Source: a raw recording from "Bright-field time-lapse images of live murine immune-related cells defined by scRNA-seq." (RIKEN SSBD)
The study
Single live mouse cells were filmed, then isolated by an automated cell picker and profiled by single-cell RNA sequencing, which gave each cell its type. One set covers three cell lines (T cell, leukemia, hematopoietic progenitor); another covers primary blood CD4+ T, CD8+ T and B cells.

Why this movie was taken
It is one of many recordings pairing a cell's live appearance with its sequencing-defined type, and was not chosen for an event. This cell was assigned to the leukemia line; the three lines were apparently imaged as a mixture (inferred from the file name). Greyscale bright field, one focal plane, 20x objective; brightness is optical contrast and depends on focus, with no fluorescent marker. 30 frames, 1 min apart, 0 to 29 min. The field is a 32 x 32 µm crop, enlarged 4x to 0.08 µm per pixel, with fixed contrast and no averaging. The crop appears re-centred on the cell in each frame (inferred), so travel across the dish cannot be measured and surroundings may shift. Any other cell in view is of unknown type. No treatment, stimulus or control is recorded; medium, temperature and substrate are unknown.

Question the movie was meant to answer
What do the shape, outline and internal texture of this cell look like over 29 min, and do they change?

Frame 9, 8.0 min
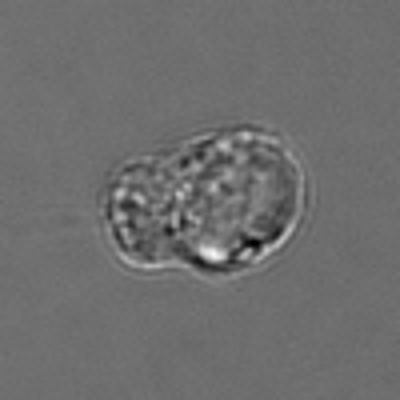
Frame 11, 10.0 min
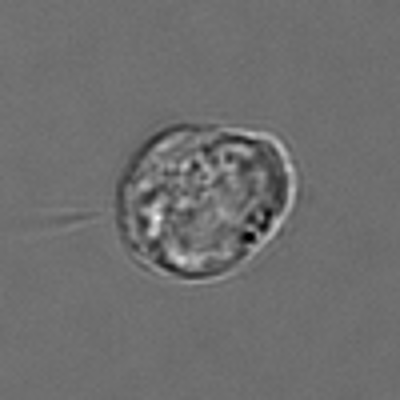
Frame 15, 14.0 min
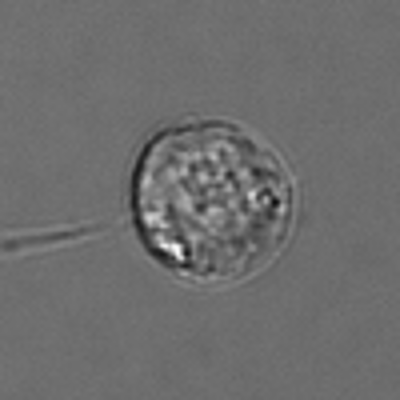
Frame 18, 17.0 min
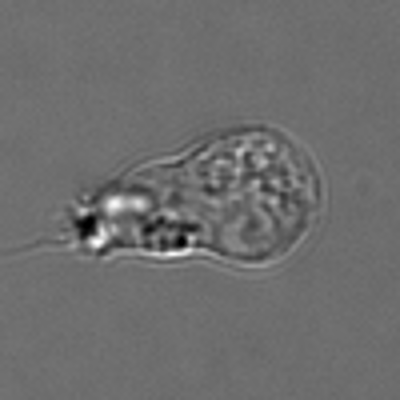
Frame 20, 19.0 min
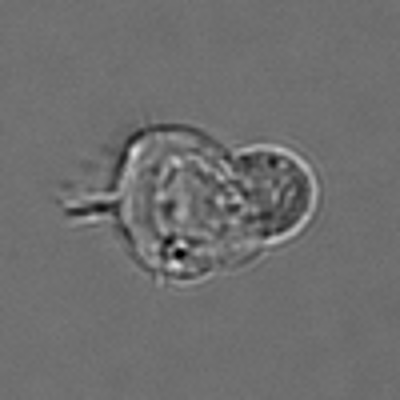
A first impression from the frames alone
The cell reverses after a rounded pause, moving back along the fibre its own rear probably left. The frames show the cell nearly round and stationary for about 5 min. A cone then forms exactly at the fibre's base (16 min), a trunk extends along the fibre (17 min), and the body moves through it (18-19 min) while the former front becomes the trailing lobe. In most leukocyte-like cells a sharp turn keeps the old rear; here the ends swap roles without the cell turning round. Inference: the remaining tether or its adhesions may bias where the new front forms, acting as a spatial memory. Chance direction or an outside cue is not excluded, since this is one event in one cell.

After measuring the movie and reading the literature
A leukemia cell backtracks along its own fibre
In one event in one cell, a crawling mouse leukemia cell stopped, rounded up for several minutes, then sprouted a new front at the thin fibre trailing from its rear and travelled back close to that fibre's line, its front and rear having swapped roles; whether the fibre caused this is untested.

This is one reversal in one cell, seen in 1 of 6 movies. Whether the fibre caused it is untested, because cutting or labelling the fibre, or scoring many roundings, was not possible here.

The cell begins as a crawling leukocyte-like cell: broad front on the right, small rear lobe on the left, thin fibre trailing from that lobe. By 10 min the lobe is drawn into the body and the cell is almost round, yet the fibre stays attached. At 16 min a spiked cone appears at the fibre base, a trunk follows, and by 18-20 min the body has passed through while the old front end becomes a trailing lobe.

The crop follows the cell, so travel was recovered by registering the fixed background: 137 of 159 pairs passed the criteria and all agree, rotated controls fail, and a debris particle stays within a quarter micrometre. The cell moved 8.8 um right in 4 min, stayed nearly still for about 10 min, then moved left at 4.75 um/min net for 13 min. Re-centring, bicubic enlargement and fixed contrast therefore cannot have produced the reversal. The one-minute interval could hide a brief rotation.

The rear lobe passed within 0.9 um of the later fibre line in 6 of 8 frames, but lay 1.7 and 2.4 um off in the other two. It most likely drew out the nearer part of the fibre; some of it predates filming. The five-minute return displacement lies 2.6 degrees off the pooled fibre line, but single-minute steps deviate by up to about 21 degrees, and the fibre itself swings between 4 and 16 degrees. The centroid stays within 0.8 um of the line for about 30 um, much of it extrapolated, then leaves it and keeps going left.

Fibre contrast rises before the cone forms, from new material or from focus. A tether-seeded front fits, but so do a conditioned path, axis memory, chance or an outside cue; the fibre lies on the old axis, so alignment alone cannot decide. The texture test for rotation is contradictory. None of five other movies combines rounding and a fibre.

The record reports no such event. The nearest paper opened, PMC8257581, shows cells reversing at the edge of their own footprints; PMC7153896 shows rounding and repolarisation at pattern ends; PMC7190671 shows trail following; PMC8595366 shows that strong rears resist becoming fronts. What remains new is a single measured example in which the next front forms at a surviving rear fibre.

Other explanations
(1) Conditioned path (footprint) rather than the fibre: same prediction, about 25%. (2) Chance or intracellular axis memory with poles swapped, fibre merely marking the axis: about 20%. (3) Outside cue on the left: would explain the continued leftward travel of about 31 um in x after 21 min; no neighbour seen, but the crop is only 32 um: about 10%. (4) Elastic recoil along a taut tether: against, the fibre is wavy at 11-13 min, spikes and broad protrusions lead, travel lasts 13 min; about 3%, though tension could help start it. (5) Pre-existing substrate fibre used as a rail: part of the fibre predates filming and its material is unlabelled; against, it moves, changes contrast, joins the rear lobe, and a similar fibre appears behind the new rear: about 1%. (6) Crop, stage or splice artefact: against, registration closure, rotated control, fixed debris, no repeated frames: about 1%.

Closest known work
Nearest: PMC8257581 (opened, passages): cells on micropatterns leave footprints, run within visited ground and reverse polarity at its edge. Same: self-made spatial memory and back-tracking. Differs: oscillations over hours, deposited matrix, no leukocyte-like tether. Left as new: one visible case of a new front forming at a retained rear fibre after full rounding. PMC7153896 (opened, passages): MDA-MB-231 cells on microlanes stop, become almost round, repolarise the other way. Same: stop-round-reverse. Differs: imposed by a pattern edge. PMC7190671 (opened, passages): HT1080 cells protrude toward and migrate along exosome deposits, sometimes on retraction fibres. Same: following deposited trails. Differs: fibrosarcoma cells, labelled exosomes, no pole swap at a tether. PMC8595366 (opened, passages): in HL60 cells a strongly polarised rear resists becoming a front; weakly polarised, slow cells can be reversed by light. Same: front-rear reversal, compatible with depolarising first. Differs: imposed stimulus in channels. PMC9763939 (opened, passages): polarised leukemic B cells with uropods; no fibre-guided reversal in the passages read. PMC7617726 (abstract only): migrasomes on retraction fibres.

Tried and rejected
Initial masks included fibre at 13, 15 and 16 min; those shape values were not used and a larger opening was applied for the track. Plotting failed in a check, fixed in 29. Hand-read debris and rear-lobe positions used the wrong display scale and were replaced by local minima at correct scale. Polar texture correlation could not exclude rotation. Registration was unreliable for plate5_37 (rank 19 of 30), so no path is claimed there. The search limit was reached. The return distance of 54 um in the first version of this report was crop displacement; the centroid value is 60 um in x.

